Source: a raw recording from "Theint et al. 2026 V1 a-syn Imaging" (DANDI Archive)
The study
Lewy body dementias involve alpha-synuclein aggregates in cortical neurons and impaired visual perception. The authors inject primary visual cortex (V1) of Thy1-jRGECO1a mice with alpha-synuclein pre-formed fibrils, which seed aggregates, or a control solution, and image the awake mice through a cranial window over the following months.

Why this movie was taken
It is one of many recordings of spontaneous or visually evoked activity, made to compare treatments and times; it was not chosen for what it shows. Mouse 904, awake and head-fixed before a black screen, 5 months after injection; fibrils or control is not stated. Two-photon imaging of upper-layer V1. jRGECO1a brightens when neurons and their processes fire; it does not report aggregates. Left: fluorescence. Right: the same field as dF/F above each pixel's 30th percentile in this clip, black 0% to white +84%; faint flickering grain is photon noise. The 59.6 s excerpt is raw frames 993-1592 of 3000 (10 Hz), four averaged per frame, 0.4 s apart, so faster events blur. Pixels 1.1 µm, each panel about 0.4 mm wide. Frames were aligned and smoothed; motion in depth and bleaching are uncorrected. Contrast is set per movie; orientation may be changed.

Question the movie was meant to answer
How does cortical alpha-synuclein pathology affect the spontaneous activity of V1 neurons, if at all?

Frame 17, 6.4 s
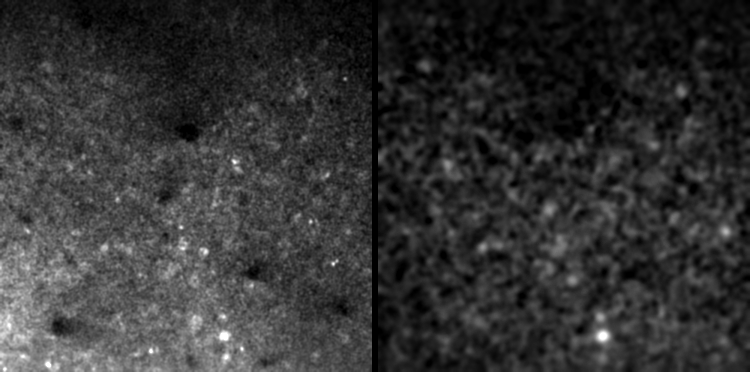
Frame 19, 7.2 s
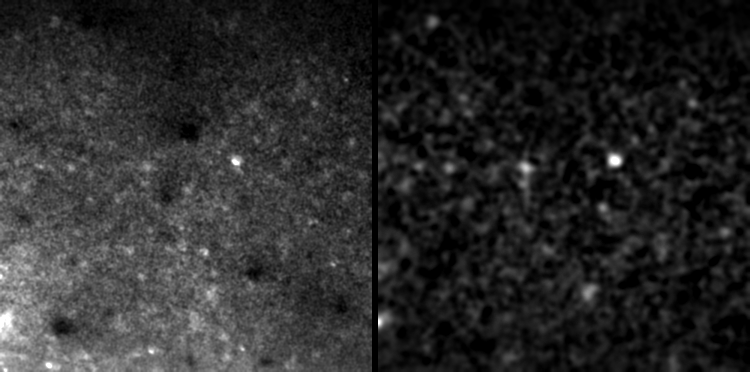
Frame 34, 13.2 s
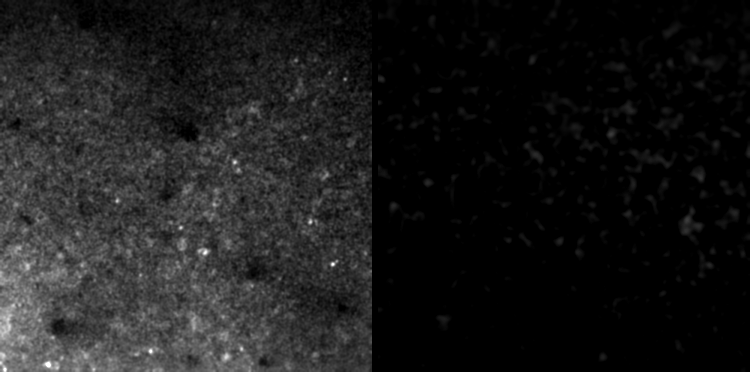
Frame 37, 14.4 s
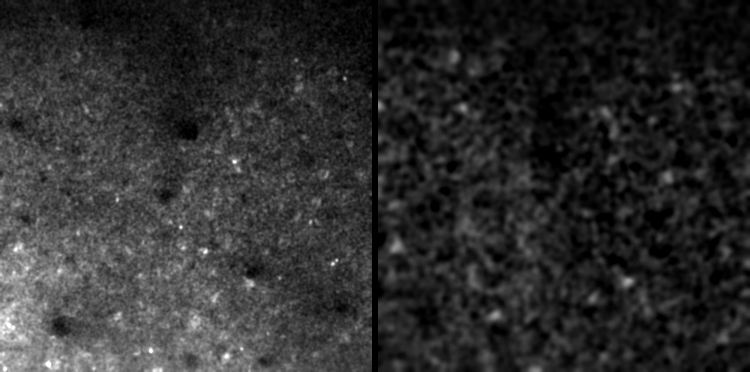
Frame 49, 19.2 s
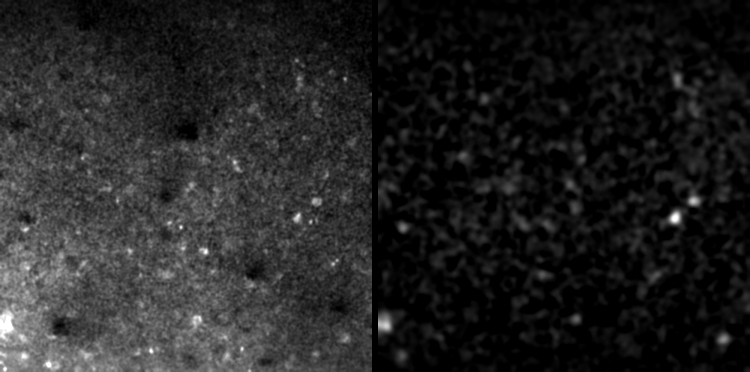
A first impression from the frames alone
A pair of distant neurons that tracks neuropil surges and movement episodes. Seen: the first soma is faint at 6.4 s, strong at 6.8 s, still raised at 7.2 s, and raised again at 20.4, 23.6, 27.2, 28.8, 42.0 and 44.0 s. The corner soma is clearly bright at 6.8, 7.2, 23.6, 44.0 and 44.4 s, with weak signal at 28.8 s. These times cluster around neuropil rises or tissue movement. Both cells are up at 6.8 s, before the 7.2 s movement, and at 44.0 s with sharp puncta, so displacement alone does not explain them. Established: locomotion and arousal modulate subsets of V1 neurons. Inference: these may be cells strongly coupled to population activity or behavioural state, unlike many loosely coupled neighbours. The reading is post hoc, because times were picked after seeing the activity.

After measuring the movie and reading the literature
Two distant V1 neurons repeatedly fire together
In one minute from an awake mouse, two visual-cortex cells 0.16 mm apart brightened together seven times, more than chance gives, but their link to whole-field surges and movement held clearly only in the first half and the cause is untested.

Cortical neurons differ in how closely they follow the activity around them. The reader proposed, from times chosen by eye, that two cells are tied to neuropil surges and movement. The direct test, running or pupil records, cannot be run: the record holds none. The stability test went against it: coupling to surges and movement is strong at 0-30 s but not significant at 30-60 s.

What is firm is the pair. The cells lie 164 µm apart. All 7 peaks of the weaker cell coincide with a rise in the corner cell, and 7 of the corner cell's 9 peaks with a rise in the weaker one. The correlation, 0.69, is the highest of 19,715 distant pairs, with p=0.003 for the whole search, and survives removal of any 4 s (0.64). It is less exceptional under harder tests: rank 3 in still frames and after regression on neuropil and motion, rank 21 in the second half, though still above its own shifted null.

Movement is the main worry. Both cells rank near the top for motion and blur, and two of the three largest movements, at 23.6 and 7.2 s, come with joint events; the largest, at 41.2 s, gives weak ones and 20.0 s almost none in the corner cell. Local structure around the cells does not change at the events, and none of 47 static bright spots follows them. Signals rise and decay over about a second.

The state link is partial. The corner cell ranks 2nd and the other 10th of 219 for neuropil coupling, and the corner cell's peaks fall on surges and motion (p=0.007 each), but it answers only 8 of 16 surges and 4 of 7 motion peaks. Common input or a small ensemble may add to it (inference).

Could processing make it? Projection is not involved: one plane. Averaging four frames hides order within 0.4 s and blurs fast motion, but cannot make separate places rise together. I used the fluorescence panel, not the thresholded one. Rigid alignment leaves depth motion. The excerpt is one minute of five, so ranks and the fading coupling may not hold over the recording.

Four of five other movies hold distant pairs above the same null, and the main movie holds ten, so such pairs are ordinary here. These two cells could not be followed. The nearest opened paper, on V1 ensembles with locomotion-correlated cells, already describes this kind; choristers and coherent neuropil are also known. The preprint could not be read, and treatment is unknown. A sound observation of low novelty.

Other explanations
1) Shared input or a small ensemble largely independent of global state: about 0.30. For: residual r 0.61, second-half r 0.53 while state coupling fades. Against: timing on surges and motion (p=0.007 each), high motion and blur ranks.
2) Movement in depth bringing both cells into the plane: about 0.07. For: motion ranks 2 and 4, blur ranks 1 and 2; the second and third largest movements (23.6, 7.2 s) coincide with strong joint events. Against: largest (41.2 s) gives weak signals and 20.0 s nearly none in B; structure around each cell does not change at the events (p 0.13 and 0.65), and regressing it out leaves r=0.66; 0 of 47 static bright spots rise at 4 or more of 8 events (maximum 2). Whole-frame axial position was not measured, so not fully excluded.
3) Neuropil bleed: about 0.03. Traces are ratios to the surround; B rises about 100% when the field rises 12%.
4) Chance pairing from searching: about 0.03 (corrected p 0.003-0.01, but rank 21 in the second half).
5) Two processes of one neuron: about 0.02, untested; both spots are round and compact.

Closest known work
Nearest, PMC8376248 (opened in passages): co-active ensembles of mouse V1 layer 2/3 neurons in spontaneous activity, with single cells correlated positively or negatively with locomotion. Same: distant co-active cells, some tied to movement. Differs: running measured, cells tracked for weeks, another indicator. Left as new: only this example, in a mouse of unknown treatment.
PMC13171287 (opened): macaque V1/V4 choristers and soloists; choristers follow cortical state, and some cells change coupling with condition. Differs: spikes, macaque.
PMC4449271 (Okun 2015): could not be opened; known only as cited in PMC13171287.
PMC5519560 (opened): V1 neuropil coherent to at least 200 µm, cell-to-neuropil coupling weaker and state-dependent. Differs: visual drive.
PMC5030095 (opened): excitatory V1 cells largely unresponsive to locomotion in darkness. Differs: running measured; here a black screen.
PMC8643497 (opened): striatal fibril seeding raises S1 pairwise correlation during whisking, not at rest. Differs: area, route; treatment unknown here.

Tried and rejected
Lateral or depth displacement (still frames, regression, local structure, 47 static spots); neuropil bleed (surround ratio); single-event coincidence (jackknife, halves); choice among thousands of pairs (shuffled-search null). A larger ensemble: only one further cell (y247 x104) reaches 5 of 8 events against a null 95% of 4, and active-cell number is not raised at most events. Following the same cells at 1 month: out of frame. The first neuropil timing test had an inverted sign and was redone. My earlier wording that the two largest movements gave little signal was wrong: the second largest (23.6 s) came with a strong joint event.

